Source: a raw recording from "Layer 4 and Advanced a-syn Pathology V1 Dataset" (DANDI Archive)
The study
Alpha-synuclein preformed fibrils, which seed Lewy-like aggregates, were injected into mouse primary visual cortex (V1), and neuronal calcium was later imaged there in vivo. The collection covers layer 4 at 3-6 months and an advanced stage at 11-13 months after injection.

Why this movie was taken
It is one of many runs, not chosen for what it shows. It is two-photon imaging of V1 in live Thy1-jRGECO1a mouse 1181, 13 months after injection; the file does not say whether this mouse got fibrils or was a control. jRGECO1a is a red calcium indicator in excitatory neurons; it brightens when they fire and does not label aggregates. The run is labelled DG, read as drifting gratings; stimulus times are not stored. Left: fluorescence, fixed contrast. Right: rise above each pixel's 30th percentile in this clip, 0% (black) to +19% (white); fine speckle is noise and embossed edges are tissue motion. The clip is 59.6 s, 150 frames, each averaging 4 raw frames taken at 10 per second (raw frames 588-1187 of 1500), aligned and smoothed, so brief events are blurred. Bleaching was not corrected. Scale not recorded; the view may be rotated or mirrored.

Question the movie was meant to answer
How does calcium signal in V1 excitatory neurons behave over time and across the field during a visual stimulation run at this late stage?

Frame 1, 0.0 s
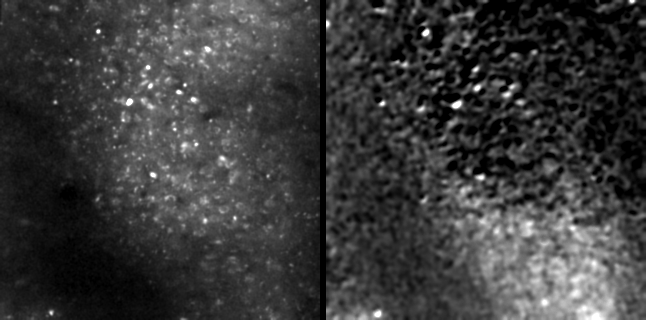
This patch of V1 holds excitatory neurons carrying jRGECO1a, their dendrites and axons forming a neuropil between the cell bodies. In visual cortex generally, thalamic and recurrent input drives orientation-tuned cells to spike, calcium enters through voltage-gated channels, and the indicator brightens, then fades over hundreds of milliseconds as calcium is cleared. Gratings should therefore recruit different subsets over time. Synuclein aggregates can disturb synapses and excitability, but this animal's treatment is unknown, so the run can show activity, not its cause.

Many somata appear as faint rings, as expected when the indicator is kept out of the nucleus. A few compact, very bright bodies may be highly active cells, strong expressers, or jRGECO1a accumulated in lysosomes, which is known for this indicator; brightness alone cannot separate these.

Activity now looks uneven. A few soma-sized spots in the densely labelled region stand above their own baseline, while most of their neighbours sit near or below it. Along one side, a broad zone is raised in both neuropil and cell-like spots, probably reflecting shared input to local processes. A slow focus shift, blood-volume change or early unbleached signal could also produce it, so whether it fades and returns matters.

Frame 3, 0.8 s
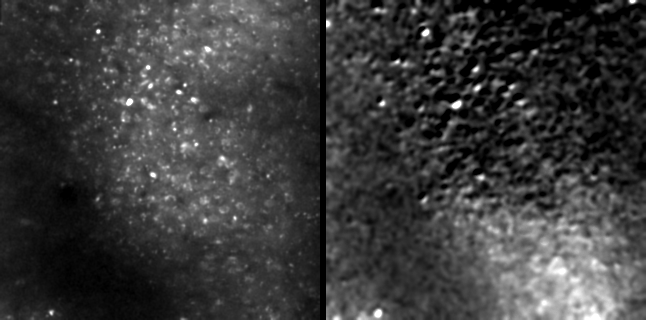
The raised zone of neuropil persists through this interval, so whatever lifts it lasts longer than a single brief spike response. Its side nearest the sparsely labelled tissue dims slightly while its far part stays high, a small redistribution that fits either changing local input or slow drift in focus.

Within that zone, one compact, roughly soma-sized patch climbs above its surroundings in two successive steps and is clearest now. This is probably one neuron, or a few overlapping processes, adding calcium faster than clearance removes it, perhaps through a short run of spikes. Its neighbours do not rise with it, which argues against a purely uniform brightness change at that spot.

In the dense region, the brightest compact bodies stay high, while a small group near them weakens. Fading would suit the end of a calcium transient, but dark edges beside these bodies mean slight tissue displacement could mimic both patterns. No coordinated, field-wide response appears.

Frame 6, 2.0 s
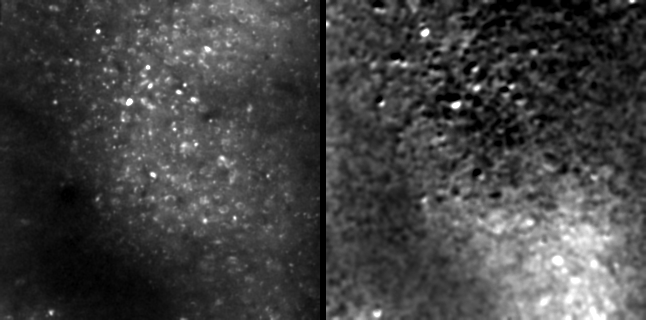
The raised neuropil zone strengthens from about 17% to 20% above its baseline, in two similar steps between 1.2 and 2.0 s. The dense region and the sparsely labelled tissue brighten at the same moments, so the zone leads a rise shared across the field. If this is activity, common excitatory drive is probably loading calcium into axons and dendrites faster than it is cleared.

Several soma-sized bodies inside the zone become distinct. The irregular patch noted earlier resolves into one round, bright body with a smaller one beside it, and another spot emerges nearer the dense region. The round body climbs from 12% to 19% while the neuropil around it gains only about 2%, as a cell firing more than its surroundings would.

The same interval rearranges the bright-dark edges around cells in the dense region, and one previously bright edge there turns dark. The tissue therefore probably shifted, perhaps in depth too, bringing different somata into focus. That weakens my earlier reading of the patch as one neuron accumulating calcium. The diffuse neuropil rise is less easily made by a sideways shift, which mainly alters sharp edges, but a depth change could still contribute.

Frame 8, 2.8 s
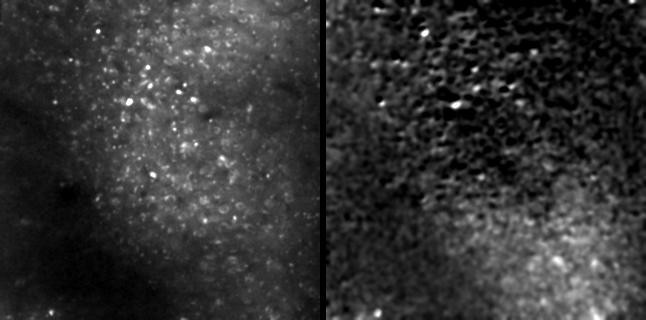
The raised neuropil and its cell-like spots now lose signal together, as expected if a shared bout of local activity ends and neurons clear calcium faster than new spikes bring it in. The zone dims slightly by 2.4 s, then much more by 2.8 s, yet stays above the rest of the field. The round body inside it stays bright through 2.4 s before fading, while a smaller neighbour below it weakens first. Such staggered fading would suit cells that stopped firing at different times.

The dense region and the sparsely labelled tissue also darken in the last step, so part of the fall is field-wide: either a drop in widespread neuropil activity or a change in focus. The dark edge that appeared beside one dense-region cell disappears in that same step, so the tissue probably moved again, and a focus change could explain much of the drop. The fall is too abrupt for bleaching, which therefore cannot account for this part of the zone's behaviour.

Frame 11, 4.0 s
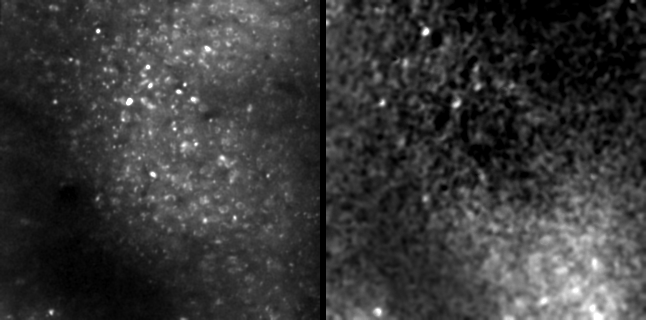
The neuropil zone recovers, so the fall at 2.8 s was a dip and not, as I suggested, the end of its bout. Signal there drops slightly further to 3.2 s, then climbs through 3.6 and 4.0 s and extends toward the dense region. Renewed synaptic drive loading calcium into local dendrites and axons could produce this second rise.

Somata within the zone do not simply follow the neuropil. The round body keeps fading as the neuropil recovers, and a weaker patch appears just below it, while the neighbour to its side stays bright throughout. Different spiking in neighbouring cells would fit, although a small depth shift could exchange one soma for another.

The bright-dark edges in the dense region soften as the zone brightens, so the tissue is probably settling, and focus may contribute to the rise. The opposite far side of the field remains dark, making the recovery regional; a tilted focus change could still do that.

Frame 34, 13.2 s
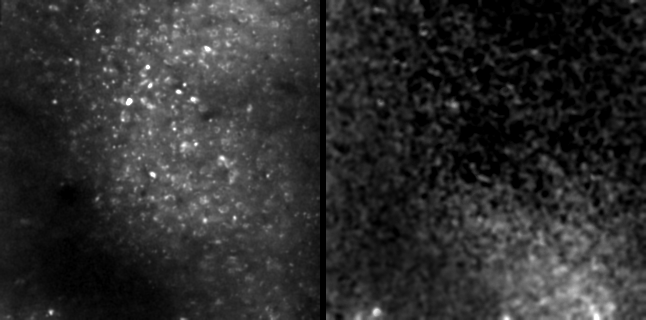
The neuropil zone brightens in repeated surges, each fading within a second or two. It falls to a trough at 4.8 s, surges at 5.6-6.0 s to about 19% above baseline, nearly its height at 2.0 s, sinks to 6% by 8.0 s, surges to 16% at 10.0 s and falls back to 6% at 11.2 s. By 13.2 s it is rebuilding, at 11-12%. With the rise at 2.0 s, the larger peaks come about 4 s apart. Such regular spacing would suit a repeated visual stimulus driving axons and dendrites, but stimulus times are unknown.

The dense region and the sparsely labelled tissue rise and fall with the zone, by less in absolute brightness. Some of the change is therefore shared by the whole field, perhaps through out-of-focus neuropil or stray light, with a larger change of the zone's own added to it.

Sharp bright-dark edges accompany the low at 11.2 s in the dense region, so tissue displacement contributes there. The compact bodies fade and return together with those edges, so I now read their earlier rises mainly as displacement, not spiking. Within the zone, the soma-like spots clear at 4.0 s are no longer distinct, which fits either quieter cells or a change in depth.

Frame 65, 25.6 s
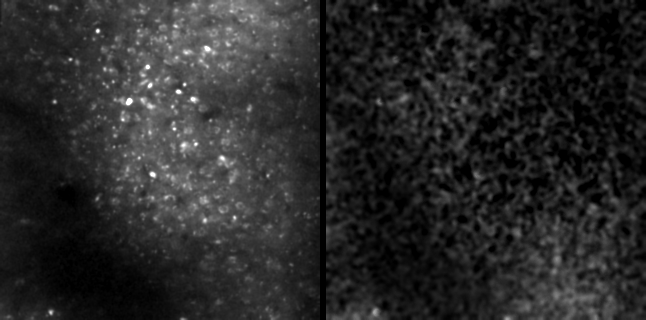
The neuropil zone keeps surging about every 4 s, but each surge is smaller than those before it. Peaks come at 14.0 s (13% above baseline), 17.6-18.0 s (10%) and 22.0 s (11%), with troughs near 4% at 15.6 s, 2% at 20.0 s and 3% at 23.2 s, and the zone is rising again at 25.6 s. The sparsely labelled tissue follows the same rhythm. A steady spacing kept through these cycles favours a paced cause, such as gratings driving shared input or stimulus light reaching the detector, over chance pauses in activity.

Meanwhile neuropil in the upper dense region, near baseline at 13.2 s, is faintly raised by 25.6 s. Uniform bleaching would not brighten one region while another fades, so it cannot be the whole explanation. Input may be shifting between local populations, but a slow tilt or depth drift would also produce these opposite trends.

One compact spot in the dense region brightens at 16.4 s, peaks near 18 s and stays visible, weakening, to 25 s. It could be an active cell, but it abuts a much brighter body and other bodies show displaced rims during the same stretch, so displacement is more likely. No clear, isolated somatic transient emerges here.

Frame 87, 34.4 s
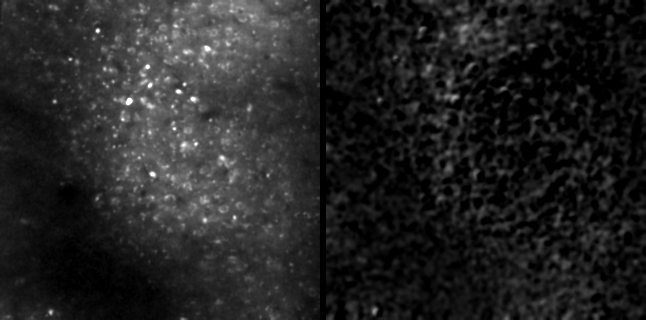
The neuropil surges continue and then change in reach. The zone peaks at 26.0, 28.4, 30.0, 32.0 and 33.6-34.0 s, so between 28 and 34 s the rises come about every 2 s, twice as often as before. The peak at 28.4 s is the largest in the zone (9% above baseline) and takes in most of the field. Those that follow weaken until the zone touches baseline at 32.8 s.

The surge at 33.6-34.0 s then lifts zone, sparsely labelled tissue, dense region and upper field together. Earlier surges also touched most of the field, but their gain lay mainly in the zone; this one raises the upper field more than any so far. Bleaching cannot cause such a rise. Synchronous input loading calcium into many axons and dendrites would suit its speed and diffuse pattern, although stray light or a brightness change could also lift everything together. Bright-dark edges are weaker at its peak than at 29-30.4 s, when the tissue visibly shifted, so sideways displacement is a poor explanation.

As the rise collapses, the upper dense region stays elevated. Edges return there at 34.4 s, so its bright soma-like spots are not secure evidence of spiking.

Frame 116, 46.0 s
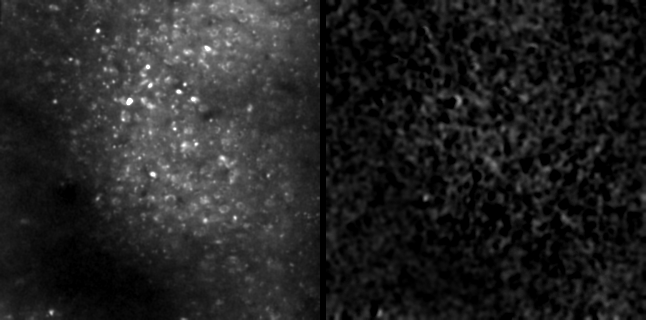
The neuropil drops to its lowest level yet, then resumes weak surges about 4 s apart. After 34.4 s signal falls everywhere to a low at 35.2-36.0 s. The old zone and the sparsely labelled tissue then rise at 37.6-38.0 s (3-5% above baseline) and again at 42.0 s (2-4%), while the dense region stays almost flat. The pacing has therefore outlasted the zone's early excess, and it now shows mainly outside the densely labelled region.

After a low at 42.8-43.2 s, signal returns first in the upper field while the lower field, including sparsely labelled tissue, stays dark, then reaches the lower field at 44.8 s. Input recruiting axons and dendrites at different times could do this, but strong edges at 44.8 s show that the tissue moved, so a tilting focal plane is also plausible.

By 46.0 s neuropil is faintly raised, mostly in the middle of the dense region, and the upper dense patch of 34.4 s has dropped back among its neighbours. The lasting move of activity between populations suggested earlier did not hold up. The brightest compact body gains a bright rim that changes sides, with a dark rim opposite, as displacement would produce. No soma shows a convincing transient.

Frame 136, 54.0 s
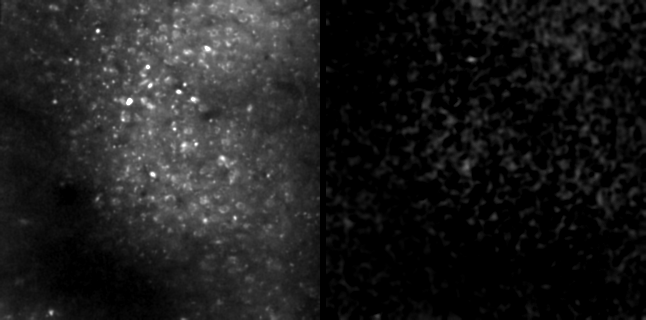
The densely labelled neuropil produces its strongest surge of this late stretch at 46.4-46.8 s. The dense region and upper field rise about 2-3%, while the old zone and the sparsely labelled tissue fade. Unlike the earlier surges, this one is confined to well-labelled tissue and strongest where labelling is bright, as expected if labelled axons and dendrites gained calcium, or if more of them came into focus. A few soma-sized spots brighten with it, but rims around other bodies shift at the same time, so their spiking is not secure.

Signal sinks by 48.4 s. The zone and sparsely labelled tissue then make a weak rise at 49.2-49.6 s, fall from 50.0 to 51.2 s, stay low through 53.2 s and partly return at 54.0 s, still below baseline. The middle and upper dense region and adjoining upper field fade less. Bleaching may lower the late baseline but cannot produce these brief rises and falls; paced input or light, added to a slow tilt in focus, could.

One small spot in the upper dense region appears by 51.2 s, holds through 52.8 s, then weakens. It abuts a very bright compact body, so motion or depth change is at least as likely as a small active cell. Coordinated somatic firing is not evident.

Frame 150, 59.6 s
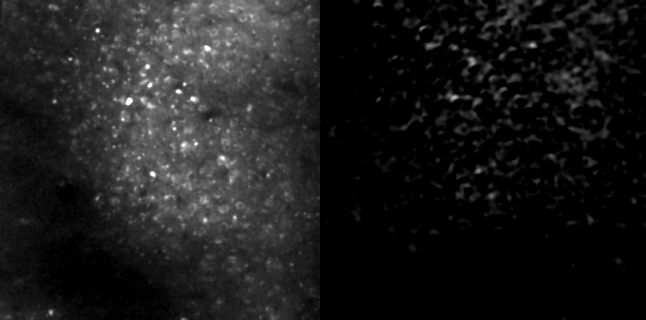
A local patch of neuropil beside the dense region briefly loads calcium, giving the clearest candidate for a real activity event in this run. Signal there is near baseline at 56.0 s, rises diffusely by 56.8 s and by 57.2 s stands about 6% above its surroundings. It holds that level until 58.8 s, then drops to about 3% by 59.6 s. At its peak it has a bright, irregular core with a branch-like extension toward the dense region, so it may be one neuron's dendrites, or several neighbouring processes. A plateau of some 1.6 s, longer than single-spike signals from this indicator last, would need sustained firing or dendritic calcium entry.

The patch lacks the paired bright-dark rims seen around compact bodies, which argues against simple sideways displacement, though a depth shift or a change at a nearby vessel is not excluded. The lower field stays below its own baseline but brightens by about 3% at 57.2-57.6 s, another of the field's paced surges. The patch begins with that surge and outlasts it, so it may be a local response to the same drive.

The small spot noted at 54.0 s persists while similar rims flank other bright bodies, so I now favour displacement for it.

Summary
Excitatory neurons in this patch of V1 carry jRGECO1a, so spiking and synaptic drive that let calcium into somata, dendrites and axons should brighten them. The signal here was mostly diffuse neuropil that surged and fell on a slowly sinking level. One zone beside the dense region dominated early. It peaked near 20% above baseline at 2.0 s and surged again at 4.0, 5.6-6.0, 10.0, 14.0, 18.0, 22.0, 26.0, 28.4, 30.0 and 33.6-34.0 s, with weaker rises at 38.0, 42.0, 44.8, 49.6, 54.0 and 57.2 s. Most surges touched the whole field but gained most in the zone; the one at 33.6-34.0 s also raised the upper field strongly. A surge at 46.4-46.8 s was different, confined to the densely labelled and upper tissue while the zone faded. By 59.6 s the lower field lay about 5% below its baseline. The brightest bodies lost only about 2% over the minute and the zone about 20%, so uniform bleaching cannot explain the decline; drift in depth or tilt, or falling regional activity, could. A local patch rose at 56.8 s and was fading at 59.6 s.

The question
The movie answers this partly. Calcium-dependent fluorescence was uneven across the field and fluctuated over seconds, mainly as shared neuropil surges with a repeat of 4.0 s. That regularity makes a link to the grating cycle plausible, and neuropil in mouse V1 is known to answer gratings more reliably than nearby somata and to be coherent over at least 200 µm [PMC5519560]. Without stimulus times, the link and any tuning cannot be shown. No soma gave a transient clearly separable from motion, although averaging and smoothing could hide brief ones. The slow decline and changing regional balance cannot be assigned to activity. Without the animal's treatment or a matched comparison animal, nothing here can be attributed to synuclein pathology.

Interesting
First, the zone's surges keep a 4.0 s repeat to the end, and sparsely labelled tissue follows them. They do not track sideways tissue shifts or image sharpness. A spontaneous run of the same mouse lacked this rhythm, but so did another of its grating runs, while two other mice showed weaker versions. A smaller rise appears even in a dark, vessel-like spot, so out-of-focus neuropil or stimulus light probably adds a uniform part; the zone's larger swing needs something more. Stimulus-linked blood-volume changes also alter two-photon signals from calcium-independent GFP [PMC12119086]. Confidence is high in the rhythm and moderate that it is stimulus-paced; how much is neural is uncertain. Stimulus records, a shuttered-laser run and a calcium-independent reference fluorophore would separate these.

Second, the patch at 56.8-59.6 s has an irregular, branch-like core, no paired rims and a plateau of about 1.6 s. It may be a dendritic event or a burst in neighbouring processes; confidence is low to moderate, since it occurred once. The unaveraged frames, volumetric imaging and a search for repeats would test it.

Third, the compact bodies remain intensely bright for the whole minute while many neighbours look like rings. They might hold lysosomal indicator, known in these Thy1 lines [PMC6181368], lipofuscin in an old animal, or persistently high calcium in unhealthy cells. Confidence is high in the persistence and low in the cause. Spectral imaging and post-hoc LAMP1 staining could identify them, and phospho-synuclein staining would show any link to aggregates.

